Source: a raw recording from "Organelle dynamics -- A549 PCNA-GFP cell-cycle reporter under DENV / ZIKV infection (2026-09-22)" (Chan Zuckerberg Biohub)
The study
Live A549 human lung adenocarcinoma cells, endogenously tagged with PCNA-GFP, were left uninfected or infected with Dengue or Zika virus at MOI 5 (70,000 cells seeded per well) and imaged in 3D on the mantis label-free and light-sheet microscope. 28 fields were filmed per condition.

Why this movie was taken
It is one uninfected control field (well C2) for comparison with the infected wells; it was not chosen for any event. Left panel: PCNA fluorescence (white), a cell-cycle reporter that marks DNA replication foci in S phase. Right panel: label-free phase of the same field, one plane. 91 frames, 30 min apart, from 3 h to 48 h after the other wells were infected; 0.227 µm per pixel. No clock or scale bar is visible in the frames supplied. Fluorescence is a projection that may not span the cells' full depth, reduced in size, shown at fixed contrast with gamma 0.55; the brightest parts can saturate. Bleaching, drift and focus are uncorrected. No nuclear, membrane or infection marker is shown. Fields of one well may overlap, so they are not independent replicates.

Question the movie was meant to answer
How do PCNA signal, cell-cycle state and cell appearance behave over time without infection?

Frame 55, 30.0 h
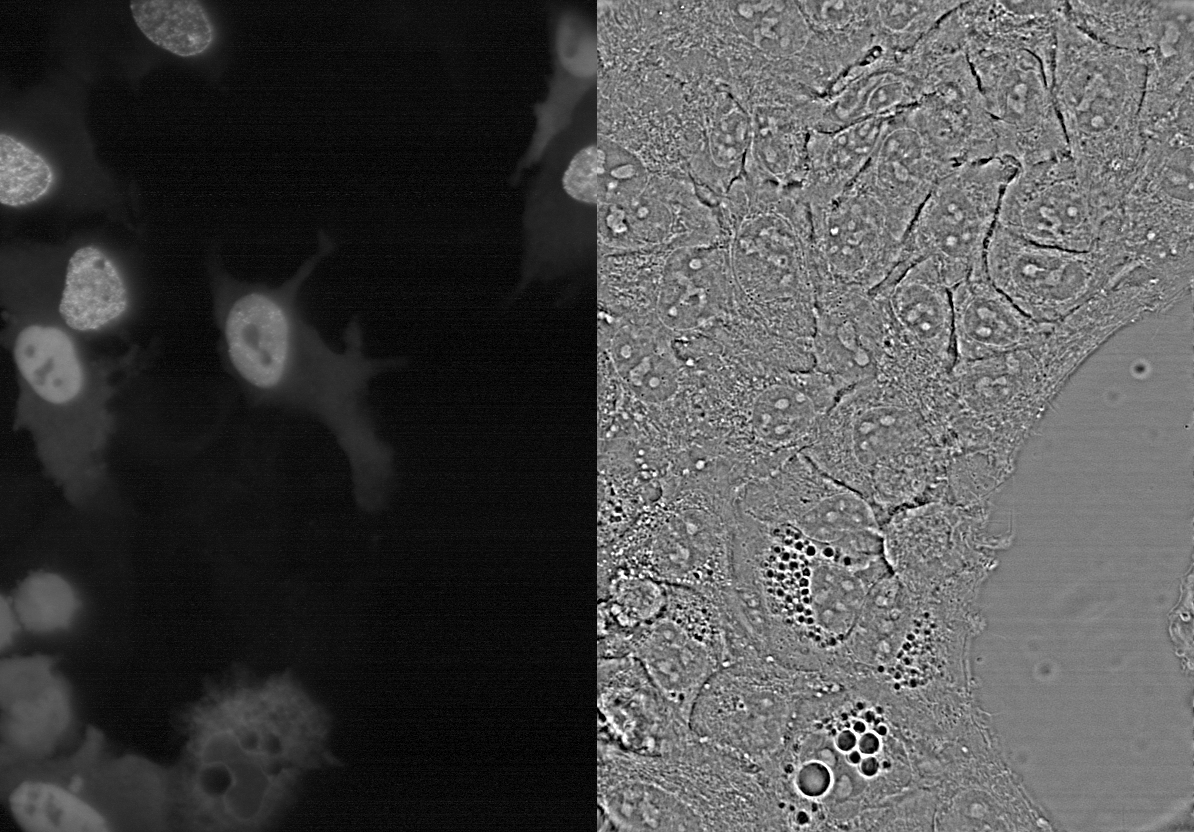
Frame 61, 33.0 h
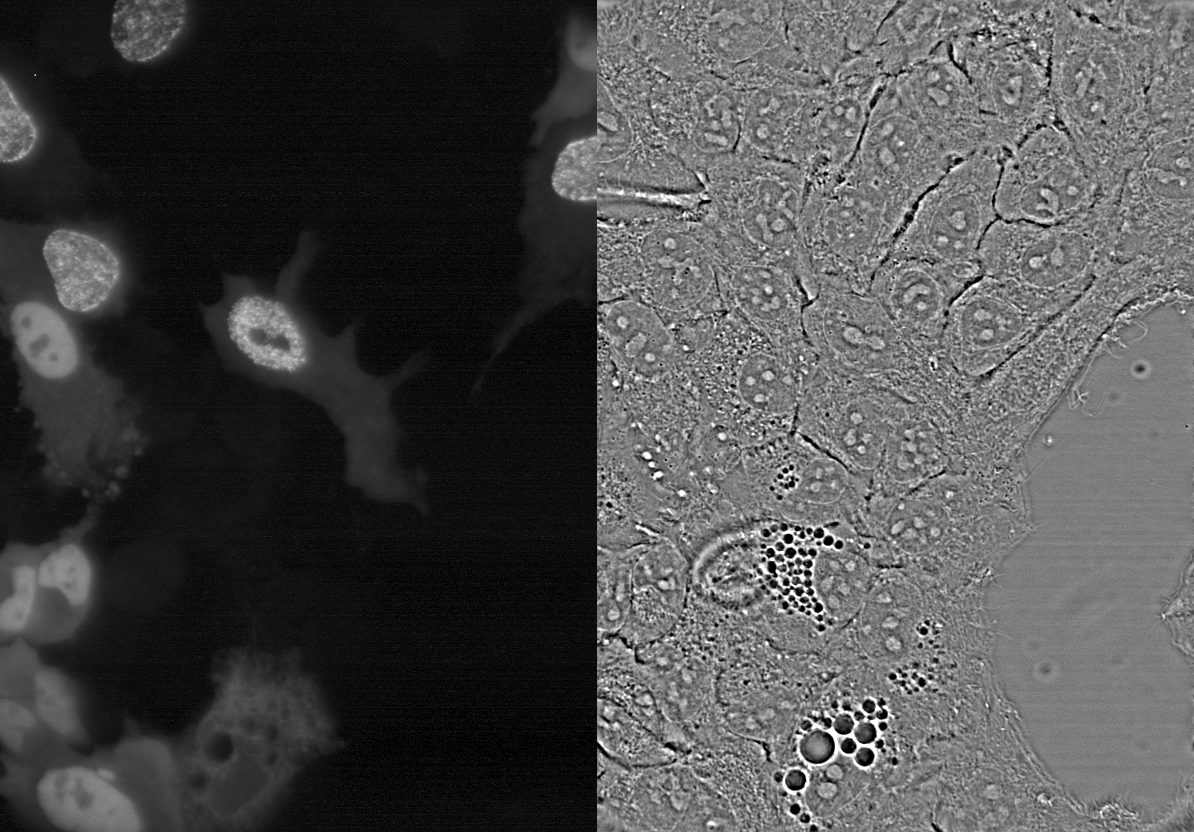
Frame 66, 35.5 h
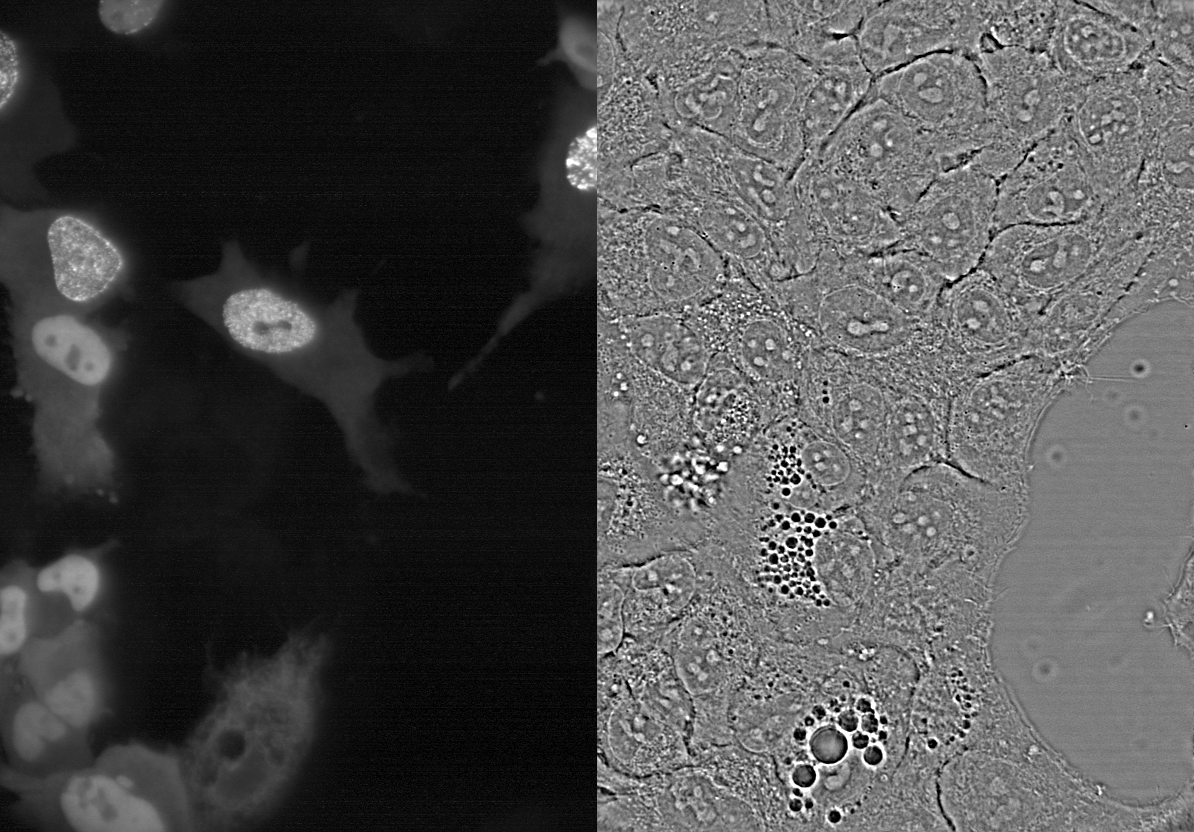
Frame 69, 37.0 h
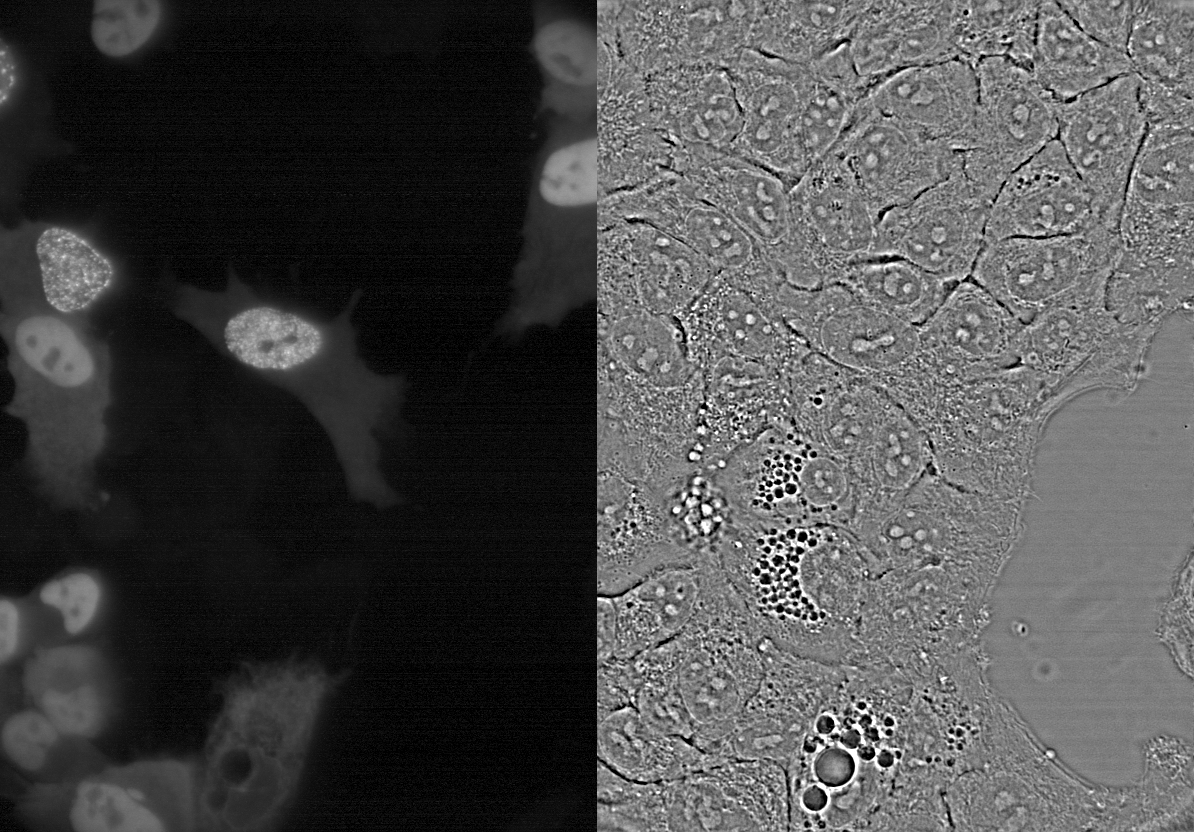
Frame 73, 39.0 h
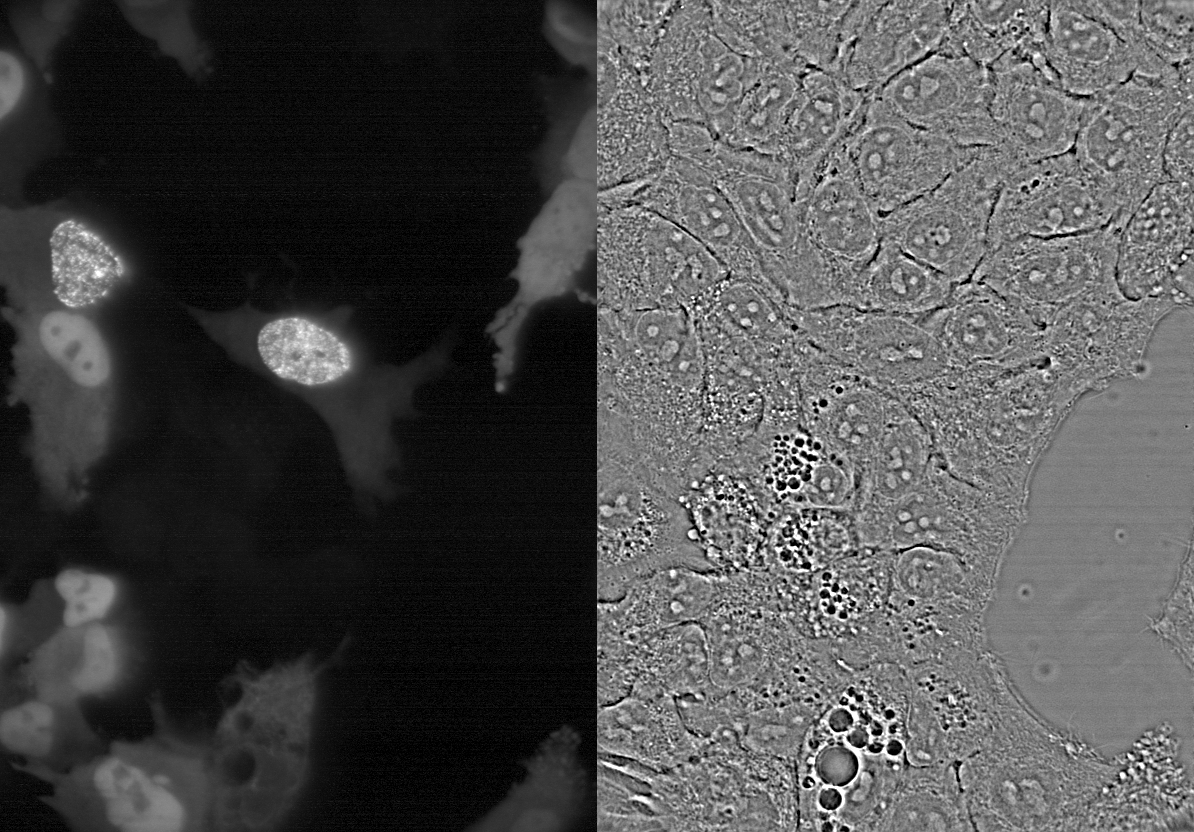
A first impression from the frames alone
PCNA-containing bodies shed by the smooth daughter coincide with a contracting neighbour. Seen: small PCNA-containing bodies appear at the tip of the smooth daughter at 33-33.5 h, and again at 35.5-36 h with a few left near 37.5 h. By relative position they sit where an untagged cell contracts and divides at 33-33.5 h and where the refractile granular cluster lies at 35.5-37.5 h. My notes treated the two events separately. Inference: the contracting neighbour may pull the attached lamella into fragments, or take up pieces of it (trogocytosis), so the blebbing would be imposed from outside instead of being a sign of stress in the smooth cell.

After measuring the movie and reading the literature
Edge blebs of a spreading cell, not shedding
A labelled lung-cancer cell grows a burst of tiny bubbles along its edge while an unlabelled neighbour divides beside it, but it makes such bubbles at other times too, other cells make them facing empty space, and no lasting transfer to the neighbour was detected.

First, what cannot be settled: whether any body was inside the neighbour, or pulled by it. That needs z-sections, membrane labels and faster frames. The fluorescence is a projection and the phase a single plane, so overlap may be projection alone.

A549 cells carrying PCNA-GFP keep some protein in the cytoplasm, so pockets of cytoplasm at the edge glow faintly. One smooth daughter shows a burst of such pockets, about 2 µm wide, at 33-34.5 h: 27.5 per frame against 8.5 before and 10 at 35 h. The rise holds at 4 of 4 thresholds and the empty control gives none in those frames. An untagged neighbour rounds at 33 h and divides; a granular cluster, probably its progeny, overlaps the tip until it respreads near 38-39 h.

The proposed cause is not supported. At 33 h, 0 of 26 bodies lay within the neighbour's outline, the nearest 6.4 µm away. Over the burst 30 of 110 lay inside, against about 22 expected from its share of the rim. The segmented cell was larger at 34 h than at 32.5 h at 4 of 4 thresholds. Detached-looking bodies appeared in 6 of 21 frames, none detected beyond two consecutive frames, and none at 38.5-41.5 h, though dim pieces would be missed.

The same cell carried phase-bright beads after its own division and later. In field C_2_0046, 396 of 853 detected edge bodies bordered bare substrate. Edge bodies were seen in 2 of 3 other movies, all from the same well.

Several results count against this ordinary reading. In the later episode, 18 of 52 bodies lay inside the refractile outline, twice the expected 9, although their number was unremarkable (14 of 55 shifts as high). An earlier neighbour division also coincided with a rise, and together the two ranked first of 55 shifts, with windows chosen afterwards. At the strictest brightness cut the cell area dipped briefly at 33 h. Yet the central tagged cell showed no burst at 2 of 2 contact divisions, so the association is 2 of 4, both on one cell.

The best reading, about 75%, is ordinary edge blebbing of this cell as it spreads, a known behaviour (nearest paper opened: PMC3989058). A neighbour's division may trigger it; that is inferred and is all that would be new. Pulling is a minor rival, uptake unlikely. Migrasomes match in size, but none was seen left behind. The record has no paper.

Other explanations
1) Neighbour pulls the lamella into beads, without transfer: about 14%. For: timing; event-2 enrichment (18 of 52 vs 9 expected); thin strand at frame 61; dip in bright area at frame 61; mitotic HeLa cells strengthen adhesion to neighbours (PMC10104879). Against: first bodies 6.4 µm or more from the outline, many far from it, area grows, no burst at 2 of 2 divisions beside the central cell.
2) Trogocytosis or uptake: about 3%. For: projected overlap. Against: no bodies detected in the contact box in frames 72-78. Untestable here: a projection against one phase plane cannot show 'inside'; quenched or dim pieces would be missed.
3) Migrasomes or retraction-fibre vesicles: about 4%. For: size range 0.5-3 µm (PMC9786993). Against: no bodies seen left behind on substrate.
4) Stress or death blebbing: about 2%. Against: cell survives to frame 91.
5) Artefact: about 2% for the burst as a whole. Noise fails the empty control. Projection could create the overlap with the neighbour, and refraction by the granular cell could alter bodies inside it, but not the 26 of 26 outside it at frame 61. Gamma was undone before counting. Display clipping does not affect these dim bodies. The single bright spot at frame 81 could be an artefact.

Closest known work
NEAREST: PMC3989058 (opened at passages), review: blebs are pressure-driven protrusions made in migration, apoptosis and cytokinesis. Same: class and context. Differs: no PCNA-GFP, no neighbour division. Left as new: only the possible trigger by a dividing neighbour, unproven here.
PMC9786993 (opened at passages): migrasomes, 0.5-3 µm, can be engulfed by surrounding cells. Same: size. Differs: made on retraction fibres left behind.
PMC10104879 (opened at passages): mitotic cells strengthen adhesion to neighbours. Same: a possible pull. Differs: no neighbour blebbing in passages read.
PMC12324399 (opened at passages): daughter-cell reinsertion drives neighbour rearrangement. Differs: organoid and model; no blebs in passages read.
PMC5505699 (abstract only): mitotic entosis, whole-cell engulfment. PMC2806835 (abstract only): of the fluorescent proteins tested, trogocytosis onto lymphocytes moved only membrane-anchored ones.

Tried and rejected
Fixed-threshold spot count: inflated late because cytoplasm brightens; replaced by a scaled threshold. A check correlation of spots with granular phase area (rho 0.69): it favours the first reader but both trend with time and lipid droplets dominate the texture. Automatic 'granular peak' locator: locked on lipid droplets; replaced by hand-drawn circles in a check, accurate only to a few pixels. Left/right-half split (16.5 right, 11.0 left in frames 61-64): weaker than the distance test, since 'left' can still be near the neighbour. Automatic bead-cluster search: mostly S-phase foci and nuclear edges; only visually checked C_2_0046 cases used. Four other candidate divisions: saturated, no contact, tagged cell itself, or ambiguous. A check failed on an import.

